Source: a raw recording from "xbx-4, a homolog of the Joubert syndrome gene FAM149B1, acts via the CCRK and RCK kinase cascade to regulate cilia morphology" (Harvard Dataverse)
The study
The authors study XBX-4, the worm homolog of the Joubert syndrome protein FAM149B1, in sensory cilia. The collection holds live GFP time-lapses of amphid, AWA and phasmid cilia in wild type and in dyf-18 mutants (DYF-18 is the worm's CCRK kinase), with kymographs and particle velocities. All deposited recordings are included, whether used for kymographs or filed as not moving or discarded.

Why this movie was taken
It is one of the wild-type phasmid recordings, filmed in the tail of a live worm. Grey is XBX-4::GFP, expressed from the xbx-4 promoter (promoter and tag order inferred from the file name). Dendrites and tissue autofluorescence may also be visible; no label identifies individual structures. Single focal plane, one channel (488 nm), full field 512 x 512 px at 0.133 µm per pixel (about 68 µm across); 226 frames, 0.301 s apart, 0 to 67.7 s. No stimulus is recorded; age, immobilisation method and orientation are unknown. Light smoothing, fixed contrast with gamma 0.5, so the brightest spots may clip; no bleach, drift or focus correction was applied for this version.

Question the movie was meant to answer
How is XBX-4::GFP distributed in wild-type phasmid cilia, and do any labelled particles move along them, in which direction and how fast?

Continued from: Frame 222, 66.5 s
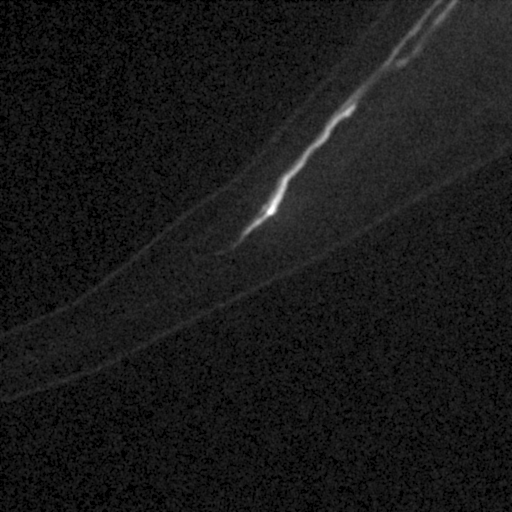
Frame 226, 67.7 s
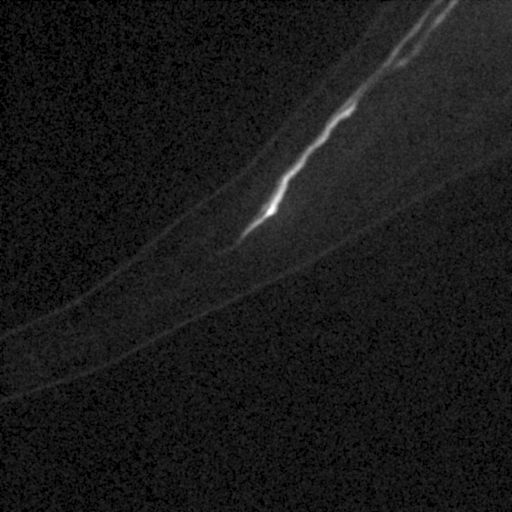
XBX-4 ends the recording distributed much as it began: it fills the dendrites, peaks at the presumed ciliary bases and at the dendritic accumulation, and falls along the cilia. Over these last 1.2 s the distal end dims a little but still reaches about 9 µm, so nothing has withdrawn.

Across 67.7 s a small part of the protein does move. In the first 5 µm of the cilia the weak fluctuations carry about twice as much tipward as return movement, at about 1 µm/s, in every third of the recording. The dendrites and the tissue beside the cilia show no such bias at this speed. The match to anterograde IFT in phasmid cilia, which exceeds 1 µm/s away from the transition zone (PMC9300729), makes it likely that some XBX-4 rides the trains, although without an IFT marker that is an inference. Beyond about 5 µm no lasting direction is resolved, and return traffic is not seen.

The dendrites above the fork lose more than half their brightness while the stretch nearer the bases gains about a fifth, and the tail outline narrows by about a tenth of a micrometre. A slow focus drift explains these together. The peaks persist, but only photobleaching or single-molecule tracking would show how long individual molecules stay.

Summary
The wild-type phasmid neurons carry XBX-4::GFP along their dendrites and into the cilia, with a steep fall toward the tips. Two labelled dendrites, probably PHA and PHB from one side, meet at a fork and run toward the tail. XBX-4 peaks at the presumed ciliary bases and at a second site about 17 µm nearer the cell bodies, and both peaks hold their places from 0 to 67.7 s. On top of this steady pattern, a small part of the protein in the first 5 µm of the cilia moves toward the tips at about 1 µm/s.

The ciliary signal falls about threefold between 4.5 and 6 µm beyond the base, and a faint ending can usually be traced to about 9 µm. That ending flickers from frame to frame close to the noise, without following any movement of the tail outline. Over the whole recording the dendrites above the fork lose more than half their brightness and the dendritic accumulation about a quarter, while the dendrite nearer the bases gains about a fifth. Bleaching cannot brighten one part, so slow focus drift is the likelier cause.

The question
On distribution the answer is fairly clear: XBX-4 occupies dendrites and presumed cilia, is concentrated at the presumed bases, and is weak distally. The frames at 0.0, 28.3 and 67.7 s show this pattern persisting, although no marker identifies the base or segments.

On transport, the answer is a qualified yes. Single particles are mostly too faint to follow, but taken over all frames the weak fluctuations between about 1 and 5 µm carry roughly twice as much tipward as return movement. The preferred speed is about 1 µm/s, with a likely range of 0.9 to 1.3 µm/s. The bias is present in each third of the movie and absent along the dendrites and beside the cilia. The clearest single run, at about 25 to 27 s, advances some 3 µm at about 1.2 µm/s. Phasmid IFT speeds rise from about 0.5 µm/s at the transition zone to over 1 µm/s (PMC9300729), so anterograde IFT is the likely cause. No return movement is resolved, and none in either direction holds up beyond 5 µm; both could be hidden by low signal. Single-frame changes at the tips should not be measured as transport. Among other wild-type recordings, one shows a weaker tipward bias and a shorter one shows none that is reliable, so the result needs a brighter label or more animals.

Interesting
1. Most XBX-4 looks stationary while a small part moves outward, with no visible return. Molecules may ride trains outward and come back by diffusion, or return trains may carry too few to see. I am fairly confident of the outward bias and unsure of the return. Two-colour imaging with an IFT marker, or photobleaching a cilium and watching refilling, would test this.

2. The dendrites hold a persistent XBX-4 peak about 17 µm before the presumed bases, and smaller fixed beads above the fork. They could be varicosities, overlapping processes or local binding sites. I am confident that they persist, not what they are. A cytosolic volume marker would separate enrichment from thickness.

3. A short second strand lies about 1 µm beside the brighter one just beyond the base, roughly a third as bright, and separates best at 6.6 s. It may be the neighbouring cilium, carrying less XBX-4 or lying at another depth. Confidence is low; neuron-specific expression with volumetric imaging would test it.

